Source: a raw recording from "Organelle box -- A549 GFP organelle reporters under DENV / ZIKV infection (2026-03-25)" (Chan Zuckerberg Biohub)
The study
Live A549 human lung adenocarcinoma cells, each well carrying one GFP-tagged organelle marker, were imaged in 3D every 6 h on a spinning-disk confocal, in two uninfected wells, one dengue-infected well and one Zika-infected well per marker.

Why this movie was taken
It is one field of uninfected control well A1, one of 18 uninfected fields for this marker, collected for comparison with nine fields per virus. Left panel: GFP-tagged NPM1, a marker for the nucleolus, as a maximum projection that may not span the cells' whole depth (gamma 0.7; the brightest parts can saturate). Right panel: label-free phase of the same field, one plane, reconstructed from brightfield. 0.353 µm per pixel. There are only 4 frames, at 0, 6, 12 and 18 h after the first; cells can move, divide or detach unseen between them. In infected wells, filming began a few hours after virus was added; no virus is stated for this well. Contrast is fixed across the set; bleaching, drift and focus are not corrected. Fields of one well may overlap. Nobody chose this field for what it shows.

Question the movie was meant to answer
Without virus, do the NPM1 signal, the cells' shape and the number of cells in view change over 18 h, and if so how?

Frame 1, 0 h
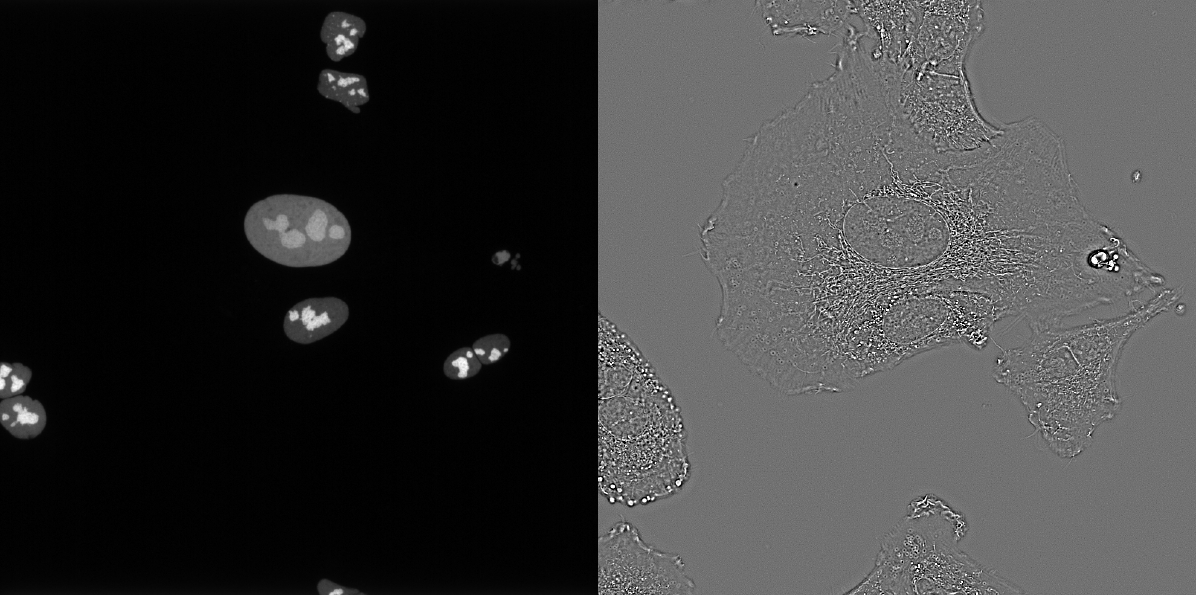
These A549 lung carcinoma cells are making ribosomes in their nucleoli, and GFP-NPM1 shows where that happens. NPM1 is known to sit mainly in the granular outer part of the nucleolus, condensing with rRNA and ribosomal proteins (PMC11312075, PMC4786410), while a smaller mobile pool exchanges with the nucleoplasm. Its partitioning and the nucleolus's shape therefore respond to rRNA synthesis and stress, and dividing cells take nucleoli apart and rebuild them. This uninfected field tests how much these features and cell number drift without virus.

At the start, most of the roughly nine nuclei hold NPM1 in bright, irregularly lobed nucleoli over a dim nucleoplasm, as expected when rRNA synthesis is active. The exception is a very large, thinly spread cell whose nucleus, about 38 by 26 µm, keeps much more NPM1 in the nucleoplasm and has smoother, dimmer nucleoli: their signal is only about twice that of the nucleoplasm, against roughly sixfold elsewhere. It is probably polyploid or senescent, with altered rRNA synthesis or NPM1 expression; one frame cannot decide. The two upper nuclei, either side of a cell border, have crumpled outlines, one with a bleb, and scattered fine NPM1 specks, so they are probably sisters that divided shortly before filming. Two closely apposed nuclei share what looks like one spread cell, so it is probably binucleate. On the giant cell's margin, refractile fragments carrying NPM1 are probably apoptotic remains, so some death preceded filming. No mitotic cell is evident.

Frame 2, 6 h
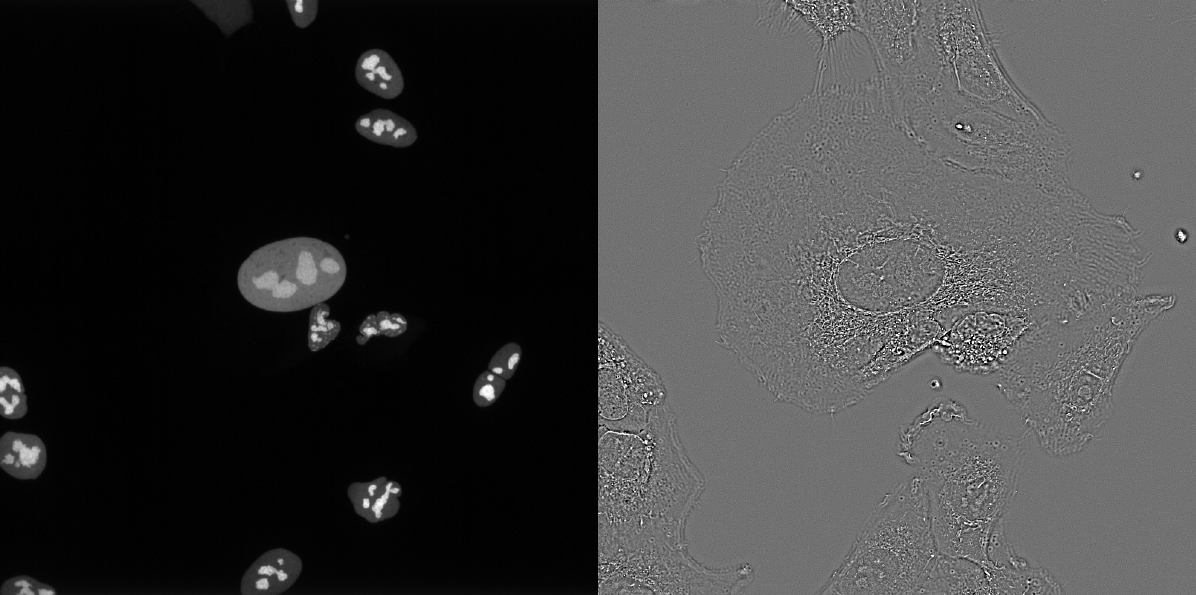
Without virus, these cells are still cycling. The ordinary nucleus beneath the giant one has probably divided unseen: two small, crumpled nuclei now lie there, with NPM1 in several irregular bodies plus many fine specks and a faint cytoplasmic haze. Each covers about 130 µm², together close to the 280 µm² of the earlier nucleus, and their summed NPM1 signal matches it too. This fits early G1, when NPM1 released at mitosis is known to return through small prenucleolar bodies that feed growing nucleoli.

Both crumpled, speckled upper nuclei have become smooth ovals with clean nucleoli and no specks, which supports reading them as sisters that have now completed nucleolar rebuilding. At the top edge, a contracted, angular cell with retraction fibres holds dim NPM1 spread through its whole body, with no nucleolus in view, and is probably mitotic.

The apposed pair stays together, favouring a binucleate cell. The giant nucleus keeps its size, its four nucleolar lobes, two of them touching, and its bright nucleoplasm, so its state is stable. The NPM1-bearing fragments have left their site and probably detached. About 14 NPM1-positive nuclei or cells are visible, up from nine. The one division adds a single nucleus, so most of the rise is entry from the edges.

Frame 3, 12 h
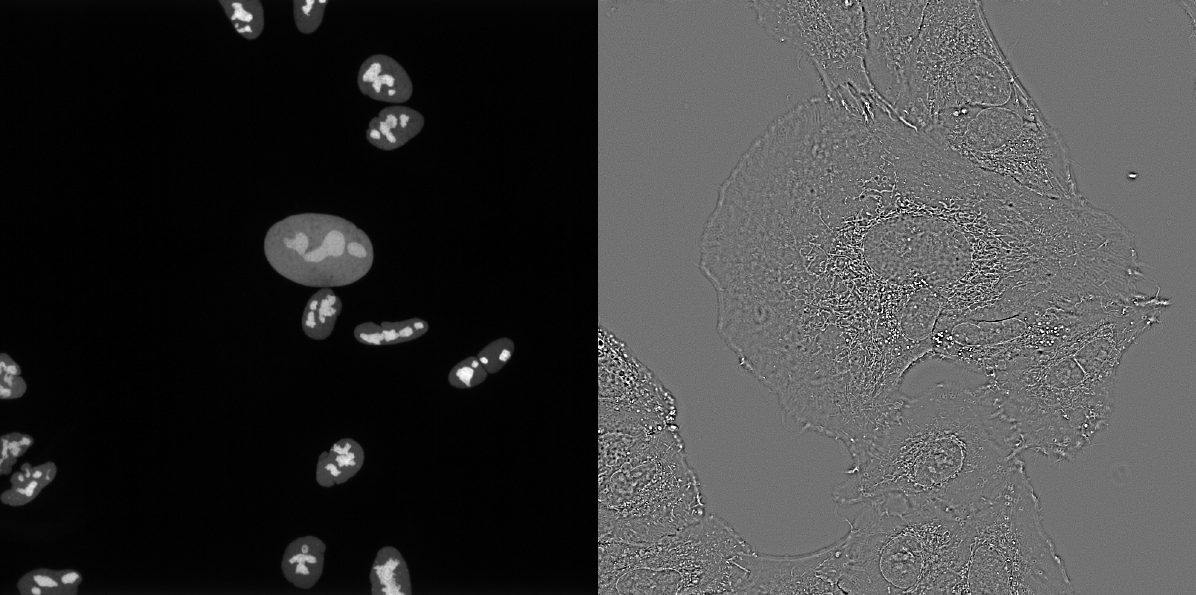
The new daughters have moved further into interphase and rebuilt their nucleoli. Both nuclei beneath the giant one are now larger, about 180 µm² each, and less crumpled. Their NPM1 specks are gone, leaving a few bright, lobed nucleoli, and the rounded cell body seen there at 6 h has flattened. This supports the early G1 reading, with prenucleolar material probably absorbed as rRNA synthesis resumed.

At the left edge, another cell has probably divided. Where one large, round nucleus lay at 6 h there are now two crumpled nuclei; the one fully in view has fine NPM1 specks, and a very faint haze lies in the cytoplasm around it, the same signs the first daughters showed.

The contracted cell at the top edge has respread, and a nucleus with sharp nucleoli now lies near its place. It has probably left mitosis, with any sister out of view.

In the giant nucleus, the lower nucleolus has joined its larger neighbour while loosening from the one it touched before. This may be slow, liquid-like coalescence, but the change of partner means shifting overlap in the projection could mimic it. Its nucleoplasmic NPM1 stays high. The apposed pair keeps its mirrored nucleoli, strengthening the binucleate reading.

About 16 nuclei are visible, up from 14; one extra probably comes from the left division and another from entry below. Cells below have advanced to contact the giant cell.

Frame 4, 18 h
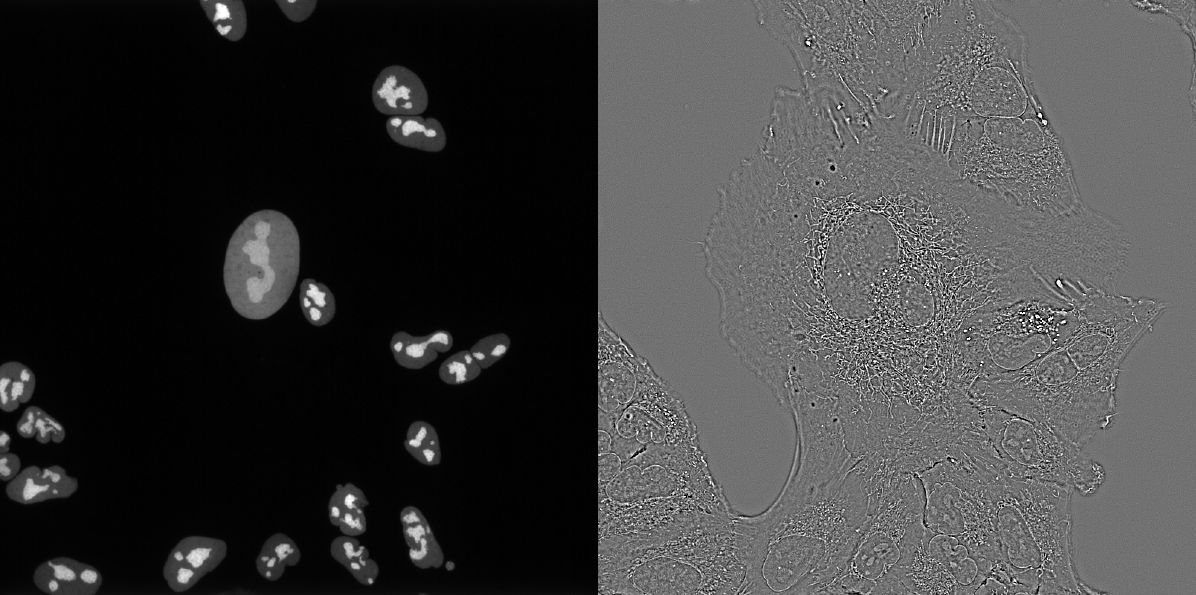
Without virus, the colony keeps filling in, and ribosome production appears to continue. About 21 nuclei are in view, up from 16. The extras lie among the left and lower cells, where division and entry remain hard to separate. Two adjacent lower nuclei with crumpled outlines may be recent daughters, and a sliver of diffuse NPM1 at the lower edge may belong to a dividing cell mostly out of view, but no mitosis is clearly caught. An NPM1-positive body about 4 µm across beside another nucleus could be a micronucleus, a sign of chromosome missegregation.

The giant nucleus has swung through roughly a right angle, probably turned by its cytoskeleton, and its nucleoli now form one continuous chain. They may have coalesced further, but the chain keeps its lobes rather than rounding up, and a projection still cannot exclude overlap. Its nucleoplasmic NPM1 stays high. The small nucleus beside it lies within the giant cell's granular perinuclear zone but keeps a dim nucleoplasm. Because NPM1 shuttles, that contrast suggests an overlapping separate cell. The other presumed daughter nucleus is now bent, with fewer, smoother nucleoli.

Neighbours have closed the gap beneath the giant cell. The free edge running from the giant cell to the colony at the left is now one smooth concave arc, probably under tension; much of it seems to be a neighbour's thin margin rather than the giant cell's own. The apposed pair remains together.

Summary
NPM1 condenses with rRNA and ribosomal proteins in the granular outer nucleolus, while a mobile pool exchanges with the nucleoplasm. Its distribution is therefore known to track ribosome production, stress and the cell cycle. At 0 h, most of these uninfected A549 cells held bright, lobed nucleoli in a dim nucleoplasm, as expected of active ribosome assembly. One giant cell instead kept abundant nucleoplasmic NPM1, and two upper nuclei with fine NPM1 specks had probably just divided.

By 6 h, those two had smooth nuclei and clean nucleoli, and an ordinary cell beside the giant nucleus had probably divided. Its two presumed daughters carried crumpled nuclei with specks, consistent with early G1. A contracted cell with retraction fibres and diffuse NPM1 was probably mitotic. By 12 h, the daughters had larger nuclei with consolidated nucleoli, the contracted cell seemed to have respread, and a cell at the left edge had probably divided. By 18 h, cells had crowded in and closed most of the gap beneath the giant cell, whose nucleoli had come to form one chain. The colony thus kept dividing and gathering while NPM1 stayed nucleolar.

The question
The movie answers this partly. NPM1 shows no field-wide loss or shift into the nucleoplasm: typical nucleolar and nucleoplasmic levels stay within about 5% over the four frames. Its changes are cell by cell: specks at 0, 6 and 12 h that consolidate within about one interval where cells can be followed, and rearranged giant-cell nucleoli at 12 and 18 h. Saturation is negligible here, but a brightest-plane projection, possibly incomplete, does not measure total NPM1. The giant cell stays spread, one cell contracts and probably respreads (6 to 12 h), and neighbours spread into contact (12 and 18 h). Nuclei in view rise from about 9 to 14, 16 and 21. Two probable divisions between frames explain only a little of this; because cells enter at open edges, the rise is not a proliferation rate. One field cannot represent all controls.

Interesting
1. The giant nucleus keeps high nucleoplasmic NPM1 in all four frames, with nucleoli only about twice as bright as the nucleoplasm, against about sixfold in its neighbours. Two other uninfected fields contain ordinary-sized nuclei with the same low contrast, so giant size or polyploidy is not required. Its nucleoli are also dimmer than its neighbours', so simple overfilling of nucleoli by excess NPM1 is not the obvious explanation; altered rRNA supply, NPM1 modification or a variant expression state are possible. The phenotype is clear, the cause uncertain. DNA content, p21, EU labelling for nascent rRNA and total NPM1 staining would separate these. Whether its nucleoli fuse or merely overlap needs fast 3D imaging, with FRAP to test fluidity.

2. Two apposed nuclei stay together for 18 h in what looks like one cell; the line between them spans only the nuclei, not the cell. This suggests failed cytokinesis, though a deeply constricted single nucleus is possible. I am moderately confident of a shared cell. Membrane and lamin staining would decide, and continuous filming would show its next division.

3. At 18 h, an NPM1-positive body about 4 µm across lies beside a lower nucleus. It may be a micronucleus after missegregation, but could be a bleb or debris, so confidence is low. DNA, lamin and centromere staining, plus mitotic filming, would test this.

